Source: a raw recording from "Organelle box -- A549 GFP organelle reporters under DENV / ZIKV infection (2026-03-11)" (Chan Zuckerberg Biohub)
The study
Live human A549 lung adenocarcinoma cells, each well carrying one GFP-tagged organelle marker, were imaged in 3D every 6 h on a spinning-disk confocal, either uninfected (two wells) or infected with dengue or Zika virus.

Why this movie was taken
It is one of nine dengue fields for this marker (well C5), within a collection comparing organelle reporters across conditions; Zika (D5) and uninfected (A5, B5) fields share its layout and fixed contrast. It was not chosen for what it shows. Left: GFP-tagged EDC4, a P-body marker, as a maximum projection that may not span the cells' whole depth; gamma 0.7, brightest parts can saturate. Right: label-free phase of the same field, one plane. No channel reports which cells are infected. Four frames at 0, 6, 12 and 18 h after the first; filming began a few hours after virus was added, exact delay and dose not given. 0.353 µm per pixel. Cells can move, divide or detach unseen between frames. Bleaching, drift and focus are uncorrected. Fields of one well may overlap and are not independent replicates.

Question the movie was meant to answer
Do the distribution and brightness of GFP-EDC4, and the cells' shape and number, change over 18 h in a dengue-virus-treated well, and if so how, compared with uninfected and Zika wells?

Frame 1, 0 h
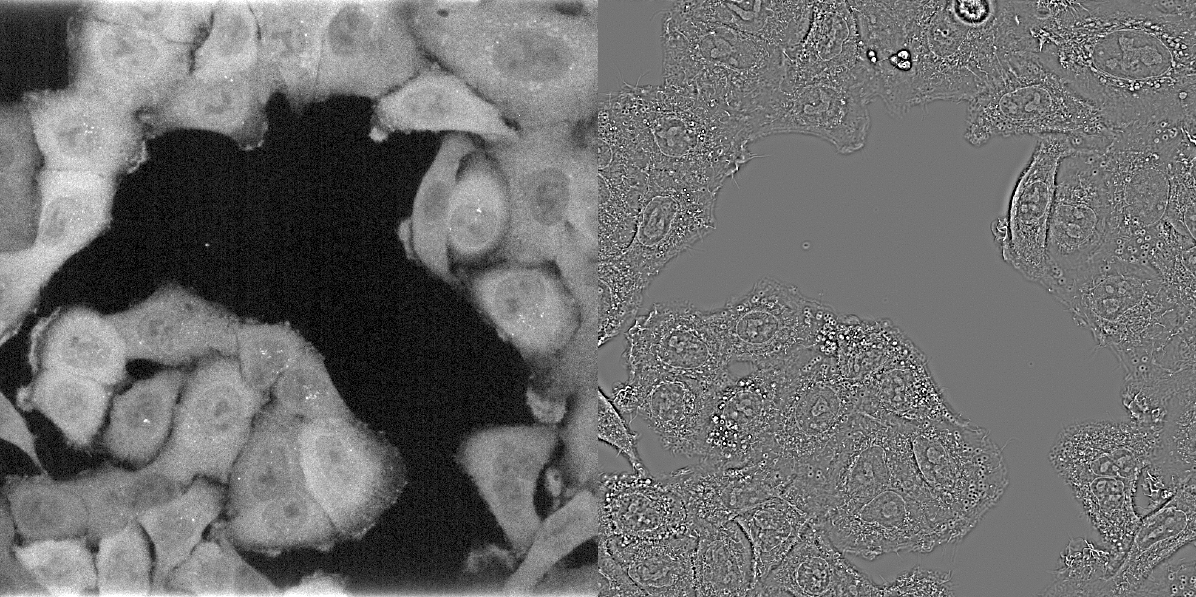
EDC4 is thought to be the scaffold that gathers the decapping enzyme DCP2 and its regulators (PMC13103063), so that deadenylated mRNAs lose their caps and are degraded. Much of this machinery normally stays dispersed in the cytosol, while a fraction condenses with translationally silent mRNA into P-bodies, which grow or dissolve as the supply of such RNA changes. Dengue brings a capped RNA genome into this cytoplasm and copies it on remodelled ER. In other work, West Nile virus shrank and thinned out P-bodies in HeLa cells, and the P-body protein XRN1 was found at dengue replication sites in A549 cells (PMC5309953), so the test is whether EDC4 leaves its granules as infection proceeds.

At this first time point, the A549 cells form spread epithelial islands around a large cell-free gap, with thin, ruffled margins where cells border open space. GFP-EDC4 is mostly diffuse, with small bright puncta, probably P-bodies, scattered or clustered near nuclei in many cells. Some punctate cells are also heavily vesiculated, so vesicle autofluorescence could contribute. Nucleoli exclude the signal; the haze over nuclei may partly be cytoplasm above and below them in the projection. Brightness varies between neighbours, probably through differences in expression and thickness. Phase shows intact nuclei, and one cell right of the gap appears to hold two; an 11 µm round body lies over a flat cell without GFP of its own, so it is probably a detached, dead cell. Nothing here identifies infected cells, and hours of virus exposure precede this frame, so it is not an uninfected baseline.

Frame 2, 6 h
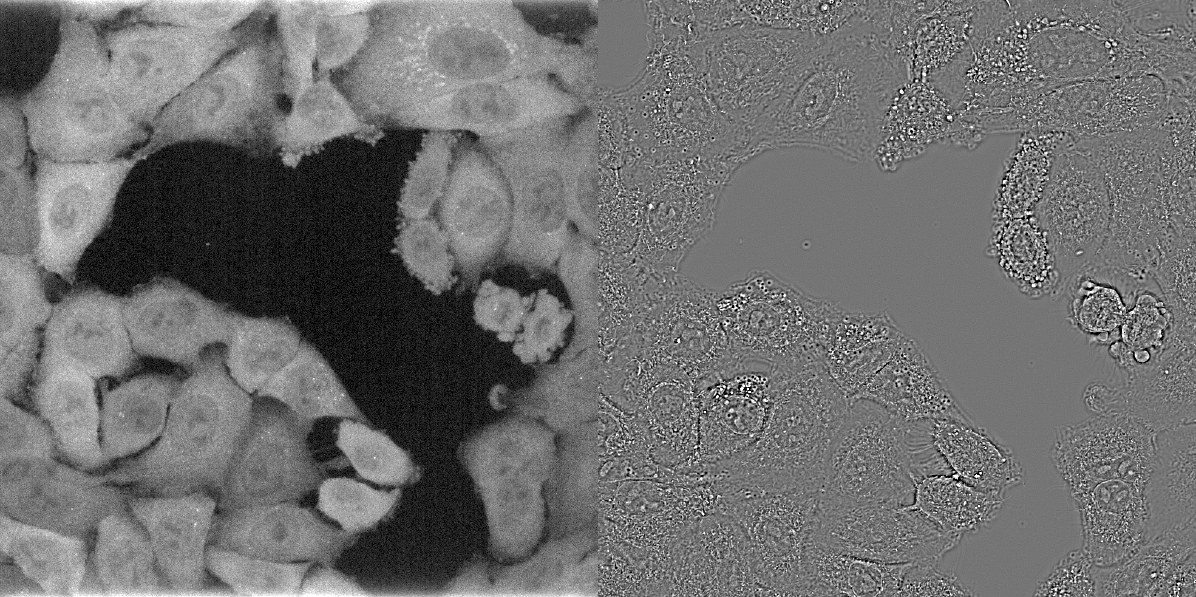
P-bodies in the lower island have become fewer or dimmer, while diffuse EDC4 persists. The two vesicle-rich cells at its free edge keep puncta, but the brightest stand out about a third less from the cytosol, and a neighbour's bright punctum has lost more than half its contrast. EDC4 may be returning to the cytosol as condensates dissolve, through viral interference or ordinary changes in mRNA supply, though a focus shift could also hide small granules. The response is not uniform: the large cell at the upper edge shows more puncta around its nucleus. Many coincide with vesicles seen in phase, already there at 0 h, so they are as likely autofluorescent vesicles as P-bodies.

The monolayer is also dividing and rearranging, as cells spread and close the pocket left of the lower island and the main gap shrinks by about a fifth. A compact, bright pair trailing retraction fibres stands where one bright cell was. Across the gap, one smooth, elongated margin cell has been replaced by two cells covered in small blebs, and one flat, punctate cell by two rounded, strongly blebbed cells. One becoming two favours cytokinesis and early respreading over apoptosis in each place. The rounded pair still contains bright puncta; in other cells P-bodies dissolve at mitosis and reform in late cytokinesis (PMC3534667). Its brightness probably owes much to thickness, and no pair identifies a dengue effect.

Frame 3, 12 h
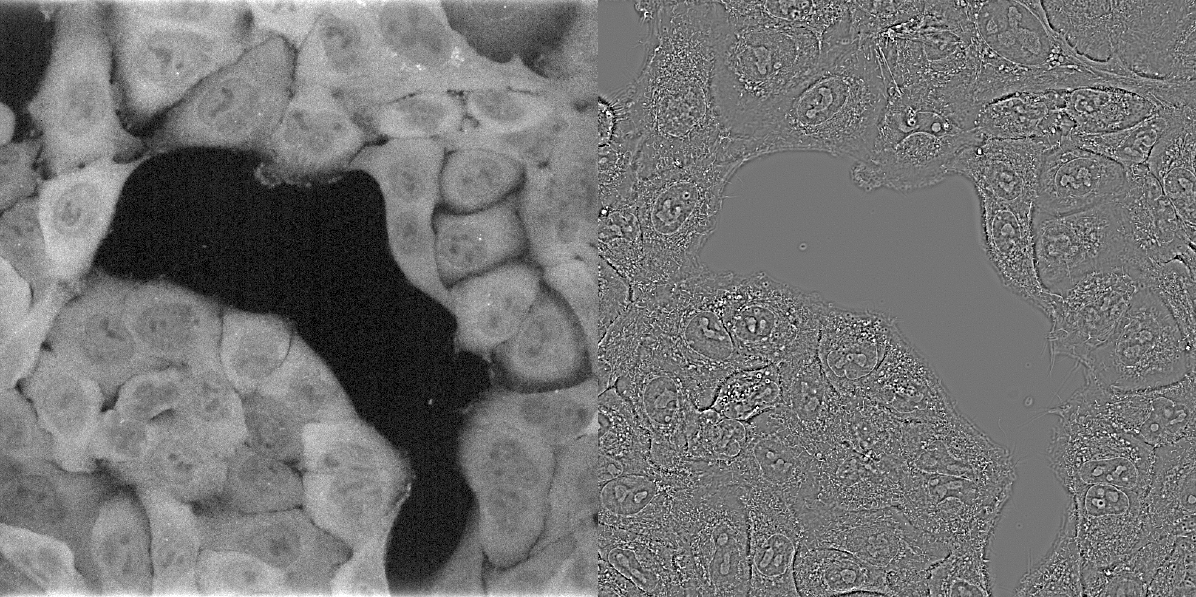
The epithelium is still proliferating and spreading, with no general cytopathic effect. The strongly blebbed pair across the gap is replaced by two flattened, adherent cells with intact nuclei, so apoptosis now looks unlikely; these are probably daughters that finished division and respread. The bright pair with retraction fibres has likewise flattened into the lower island, supporting recent division, and its brightness fell as it thinned. Beside the gap, two cells occupy the place of one large cell, and another pair has replaced the single spindle-shaped cell below the large upper cell, probably two further divisions. The blebbed margin pair has spread into a smooth edge with two nuclei. The advancing edges take another fifth of the gap.

EDC4 remains mostly cytosolic, and sharp puncta are about half as dense as at 6 h: the lower island's edge cells have lost nearly all of theirs. The large upper cell, which has shifted along the margin, is an exception. It keeps compact, bright clusters beside its nucleus, but these lie on a knot of phase-visible vesicles, which makes autofluorescent lysosomes more likely than P-bodies. A few bright puncta also persist in cells right of the gap, so condensation is not abolished. Viral interference, altered mRNA supply, recent mitosis, bleaching or focus could each contribute to the loss.

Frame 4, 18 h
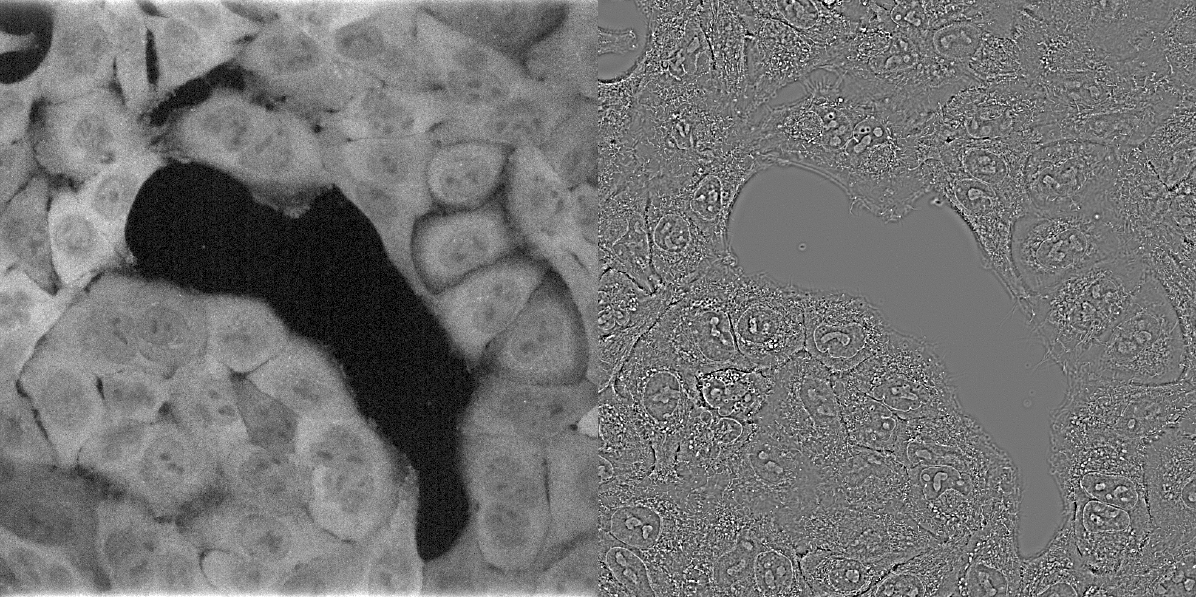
The monolayer keeps closing its gap, now about half its first size, and 18 h brings no visible wave of dengue cytopathic effect. Cells along the right margin spread inward, and epithelium now seals the gap's lower tip. On the left margin, two similarly bright cells with smaller nuclei occupy the place of one, suggesting another division. Closure is not simply additive: the ruffling upper edge extends a thin lamella forward while a cell-free cleft opens behind it, probably as cell pulling strains weak contacts. Two nuclei there share a cytoplasmic outline, where two bordering cells stood at 12 h, so this may be two tightly apposed neighbours rather than one binucleate cell. Their nucleoli, which exclude EDC4, are rounded and some look hollow.

EDC4 stays cytosolic, its diffuse brightness about 14% below 0 h, arguing against large-scale loss of the protein. The bright clusters near the upper margin have largely disappeared, and only sparse, faint puncta remain, at roughly a sixth of their starting density. Dengue-driven dispersal is not needed to explain this: two uninfected fields lost a similar share of puncta and of diffuse signal over the same 18 h. Time in culture, crowding, lower silent mRNA supply, bleaching or focus common to the wells could do it, and a small dengue contribution could still be hidden.

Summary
EDC4 scaffolds mRNA decapping factors. Its diffuse pool exchanges with P-bodies, condensates of silent mRNA and decay proteins whose size and number depend on RNA supply. At 0 h, the A549 cells carried mostly cytosolic EDC4 with scattered puncta, most evident in the lower island. By 6 h that island's puncta had become fewer or dimmer, while a large vesicle-rich cell at the top showed many puncta around its nucleus. By 12 h few puncta remained apart from that cell's bright clusters, and at 18 h only sparse, faint ones, although diffuse EDC4 persisted.

Meanwhile the epithelium grew. Three single cells were replaced by compact or blebbing pairs by 6 h, and these flattened by 12 h, probably daughters respreading after division; more pairs appeared by 12 and 18 h. The lower island joined the left margin by 6 h, and spreading and proliferation halved the gap and sealed its lower tip by 18 h, while a small cleft opened behind the upper edge. The cells therefore kept adhesion and motility through 18 h, without widespread cytopathic effect.

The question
EDC4 puncta decline, but not in a way that points to dengue. Their density fell about sixfold here, from roughly 17 to 3 per 10,000 µm² of cell interior, and six- to sevenfold in two uninfected fields; a second dengue field fell less, about 2.7-fold. Diffuse brightness fell 12–16% in all four, which fits shared bleaching or culture effects. Cells became more numerous, from roughly 33 to 49 countable nuclei, and cell cover rose from 67% to 84%; the uninfected fields also filled (63% to 89%, 43% to 63%). Blebbing pairs at 6 h gave way to flat cells, and no wave of rounding or detachment appeared. The two Zika fields differed: cover rose only to about 65%, some cells were strongly vacuolated by 18 h, and detected puncta showed no net decline, though one cell with large foci, one saturated cell and vacuolated texture distort that count. These are a few fields from single wells, infected cells are unmarked, and bleaching and focus are uncorrected, so a modest dengue effect cannot be excluded.

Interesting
1. The large upper cell's puncta lie on phase-visible vesicles at 6 h and, more compactly, at 12 h, when others have faded. They are more likely autofluorescent lysosomes than P-bodies in a stressed cell. Confidence is moderate; DCP1A and LAMP1 staining, with a dengue marker and untagged cells, would tell.

2. The blebbing pair right of the gap at 6 h stands where one flat cell was at 0 h, and is replaced by two intact, spread cells at 12 h. Vigorous blebbing here probably accompanied division exit, warning against scoring blebs as virus-induced death. Confidence is fairly high, though six-hour gaps hide identity; imaging every few minutes with DNA and caspase reporters would test it.

3. At the upper gap edge, two nuclei with rounded, EDC4-excluding nucleoli share an outline at 18 h. Two bordering cells stood there at 12 h, so apposition is at least as likely as failed cytokinesis or fusion. Another cell right of the gap appears to hold two nuclei from 0 h onward, so such cells need not arise during filming. Confidence is low; membrane, DNA and fibrillarin labels would distinguish these, and viral RNA staining would test any link to infection.

